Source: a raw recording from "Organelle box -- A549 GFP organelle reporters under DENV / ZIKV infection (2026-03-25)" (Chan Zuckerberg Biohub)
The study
Live A549 human lung adenocarcinoma cells, each well carrying one GFP-tagged organelle marker, were imaged every 6 h on a spinning-disk confocal in two uninfected wells, a Dengue-virus well and a Zika-virus well.

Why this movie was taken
It is one field of a systematic collection comparing organelle reporters with and without virus; it was not chosen for what it shows and may be uneventful. This is Zika well D3. Left: GFP-tagged ACTB (actin cytoskeleton marker), maximum projection, which may not span the whole cell depth; gamma 0.7, brightest parts may saturate. Right: label-free phase of the same field, one plane, reconstructed from brightfield. 0.353 µm per pixel, each panel about 210 µm wide. Only 4 frames, at 0, 6, 12 and 18 h after the first; filming began a few hours after virus was added, exact delay and dose not given. No channel shows which cells are infected. Cells can move, divide or detach unseen between frames. Bleaching, drift and focus are uncorrected. Other fields of this well may overlap and are not independent replicates; uninfected and Dengue movies share the layout and contrast.

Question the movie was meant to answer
Do the GFP-actin signal, cell shape or cell number change over 18 h in a Zika-virus-exposed well, and if so, how and in which cells?

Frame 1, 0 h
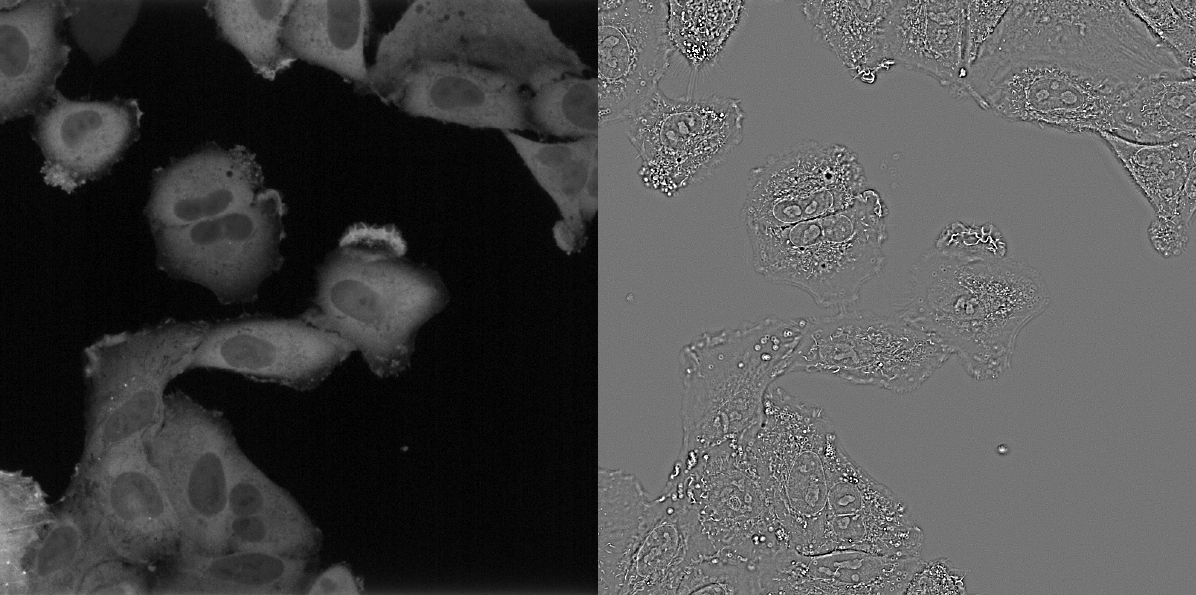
These A549 lung epithelial cells carry GFP-tagged β-actin, which cycles between soluble monomers and filaments. Cells normally polymerise filaments at the membrane to push out lamellipodia and ruffles, and use contractile and junctional actin to hold shape and neighbours. Zika virus replicates on ER membranes; in other work infected human cells gather F-actin near the nucleus (PMC10766649), and later vacuolate and die. The experiment asks whether any such change appears over 18 h, though nothing here marks which cells are infected.

At this first time point the cells look spread and viable, in loose islands with open substrate between them. Most of the visible ACTB signal is diffuse cytoplasm, dimmer over the nuclei, probably a large monomer pool that masks finer filaments. Cells differ widely in ACTB level: one at the left border is the brightest and shows a filament cable, while a few others, plain in phase, are very dim, so brightness differences between cells partly reflect how much reporter each makes. Filament-rich actin also marks free edges, above all a spiky, crescent-shaped ruffle on one central cell, whose folds appear in phase too, so this cell is probably exploring the open space. Near it, two cells press together along a boundary visible in phase, each with a lobed nucleus, one so deeply cleft that it may be double, and the lower island has small paired nuclei. Such nuclear irregularity is common in cancer lines and does not indicate infection. I see no widespread rounding or large vacuoles.

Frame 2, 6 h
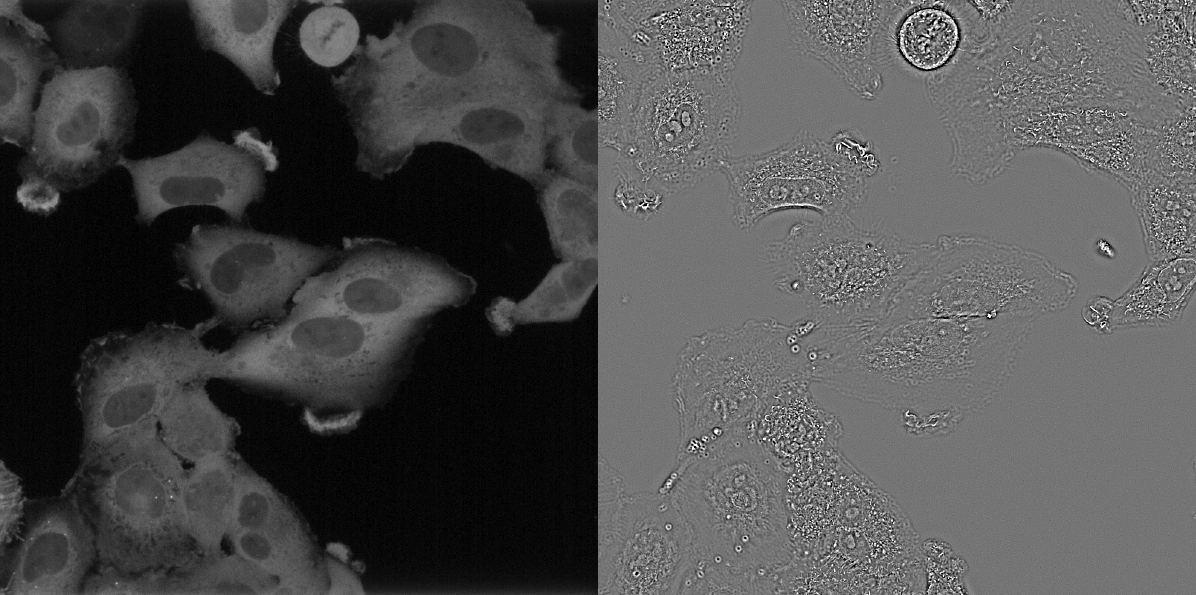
These cells remain motile and are still cycling, with remodelling mainly at their edges rather than an obvious collapse of the cytoskeleton. The central pair has probably come apart: two cells with the same elongated, lobed nuclei now lie separated, one carrying a filament-rich ruffle. The cell that ruffled at 0 h has apparently slid alongside its neighbour. Its old crescent is gone and a new one has formed on the pair's opposite free edge. Similar ruffles tip several other cells, suggesting that local actin polymerisation is repeatedly rebuilt where there is open space.

Near the top, one cell has rounded into a sphere about 21 µm across, probably the spread cell that lay there at 0 h. Its ACTB signal is even and brighter, with a narrow central band consistent with a metaphase plate. This is probably mitotic rounding, in which cortical actomyosin tension and osmotic pressure make the cell spherical, rather than death. Its thickness may account for some of the brightness. Nothing here points specifically to Zika.

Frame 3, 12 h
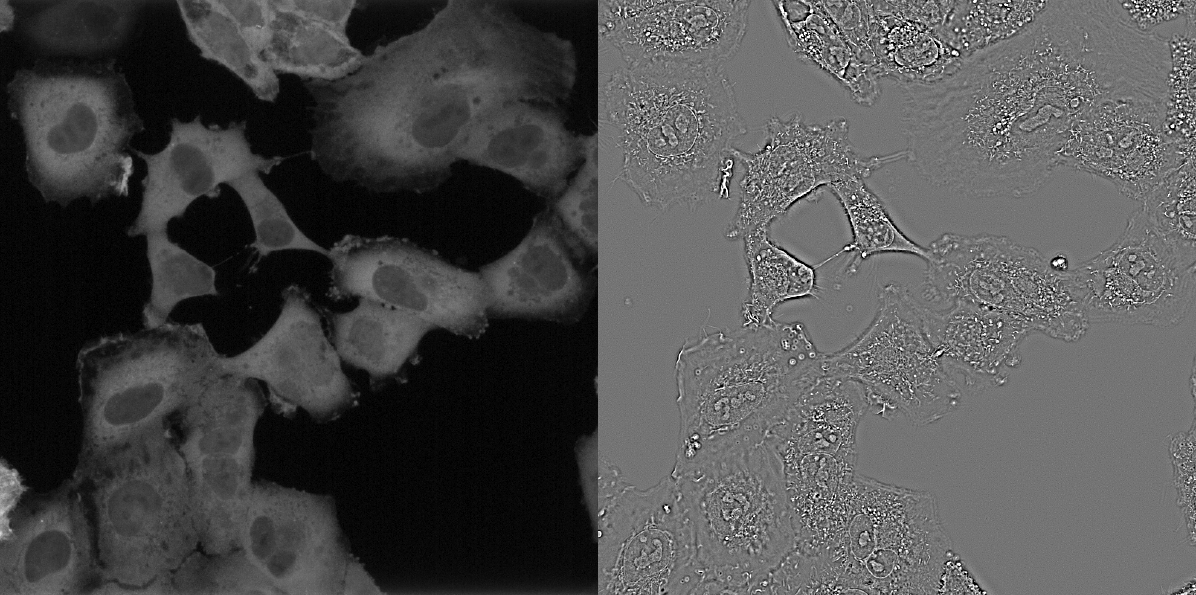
The cells keep rearranging, now through contraction and elongation as much as ruffling, and the first signs of internal stress appear. The central group has gone from about four cells to six, and two of the newcomers are small and narrow with small nuclei. Division is likely, though cells could also have migrated in and no lineage can be traced across 6 h. These two small cells have smooth, concave edges, as expected when actomyosin tension pulls on a free edge between adhesions. A thin strand joins them tip to tip, which fits sisters pulling apart, but it could equally be a retraction fibre or tether. The large central crescent ruffles have been dismantled, leaving short spikes and small ACTB-rich tufts, while a fresh ruffle marks a cell at the left.

The mitotic-looking sphere is gone. Compact cells with sharp ACTB-rich borders now lie there, some perhaps its daughters. One elongated cell holds rounded, ACTB-poor holes matched by vacuoles in phase, and the cell beside it has ACTB-poor patches around a coarse, condensed central body. Vacuoles exclude cytoplasmic actin, so the holes need not mean filament loss. At the upper right border, cells with almost no reporter are packed with coarse round bodies in phase. Infection could produce this, but so could other stress, and most cells still look spread and healthy.

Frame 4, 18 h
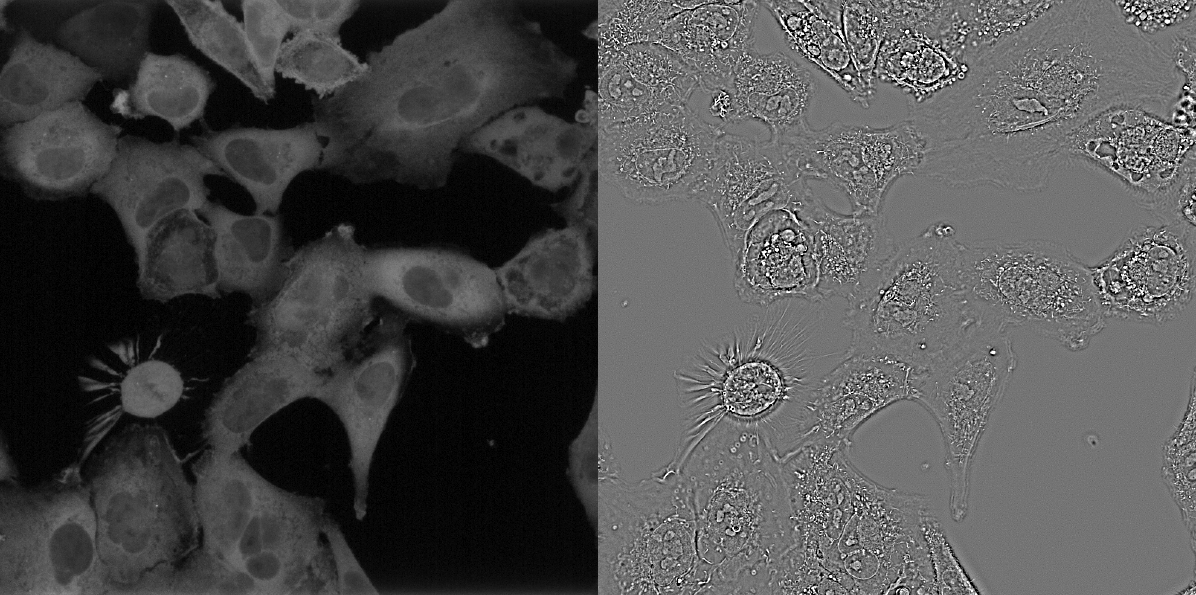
Internal damage or stress now shows in more cells, while others still cycle and migrate. At the right, a cell without large vacuoles at 12 h contains several rounded, ACTB-free holes matched by vacuoles in phase, and at the field border beside it lie refractile, bleb-like bodies, probably from a dying cell. A neighbour below has become coarsely textured with small holes. In the central group, where one small cell lay, a cell has its coarse contents drawn inward, leaving an ACTB-poor ring that is smooth in phase, probably a large fluid-filled compartment. The vacuolated and condensed cells near the top persist. Zika can drive ER-derived vacuolation and paraptosis-like death in other cells (PMC6971992). Three uninfected fields at this time lack such large holes and rings, whereas two other fields of this Zika well have them. That favours a link with virus exposure, but macropinocytosis or another stress in this one well could look similar, and infection is unmarked.

At the lower left, a spread cell has probably rounded for mitosis, leaving ACTB-rich retraction fibres anchored across its former footprint. A faint central band suggests a metaphase plate, making death less likely. Broader central cells have closed much of the gap, while a neighbour trails a long tail. The field is more crowded, probably through division and immigration.

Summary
A549 cells balance actin polymerisation, which pushes out ruffles and lamellipodia, against actomyosin contraction, which pulls in edges and rounds cells for division. Over 18 h, ACTB stayed largely diffuse, with filament-rich structures at the edges. At 0 and 6 h, crescent ruffles tipped several cells facing open space, and the central pair probably separated. A cell near the top was spherical at 6 h, probably in metaphase. By 12 h, the central group had gained two small cells, and concave edges and tethers were more evident than large ruffles. By then, cells near the top already held ACTB-poor holes matched by vacuoles, or had condensed, coarse interiors. At 18 h the central gap had largely closed and a lower-left cell had rounded, probably for mitosis, leaving ACTB-rich retraction fibres on its former footprint. A right-hand cell now held large vacuoles that excluded ACTB, its lower neighbour was coarsely textured, and one central cell had an ACTB-poor ring around condensed contents. Division and motility thus continued beside stress that spread to more cells.

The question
Partly. All three features change. ACTB is redistributed by ruffle turnover, contraction and mitotic rounding (0–18 h), and from 12 h it is excluded from vacuoles and clear zones in a few cells: two near the top first, then the right-hand cell, its neighbour and the central ring cell at 18 h. Overall ACTB brightness hardly changes, so there is no sign of general actin loss, although bleaching and focus are uncorrected. Two other fields of this well contain similar vacuoles and rings at 18 h, together with blebbed, probably dying cells; three uninfected fields, from two wells, have no comparable large vacuoles or rings. This makes a virus-related effect more likely, but there is only one Zika well and no infection marker, so no change can be assigned to Zika in any particular cell. Cell number appears to rise, probably through division and immigration. ACTB-covered area grows from about 41% to 52% of the field, against 46 to 86%, 43 to 85% and 30 to 48% in the uninfected fields. Slower spread or growth is possible, but starting density and local layout differ.

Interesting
First, vacuoles appear within single 6 h intervals, near the top by 12 h and in the right-hand cell by 18 h. They could be swollen ER, macropinosomes or lysosomes. I am confident of vacuolation, moderately confident that it is commoner in this well than in uninfected ones, and not confident of its cause. Imaging every few minutes with an ER marker and dextran, then staining for Zika envelope protein, would separate these.

Second, large crescent ruffles become fewer after 6 h: bright ruffle area falls from roughly 170 µm² at 6 h to about 20 µm² at 18 h. Crowding may suppress protrusion through cell contact, or fading growth-factor or stress signals may reduce Rac activity. Confidence in the cause is low with four frames and moving cells. Ruffles counted per length of free edge in all wells, with a Rac reporter, would test this.

Third, a lower-island cell seems to keep small paired nuclei throughout, suggesting failed cytokinesis or missegregation before filming. Confidence is moderate because overlap could mimic this and identity across 6 h is inferred. The pair is present at 0 h and common in cancer lines, so Zika need not be involved. DNA and membrane labels with z-stacks and lineage tracking would resolve it.

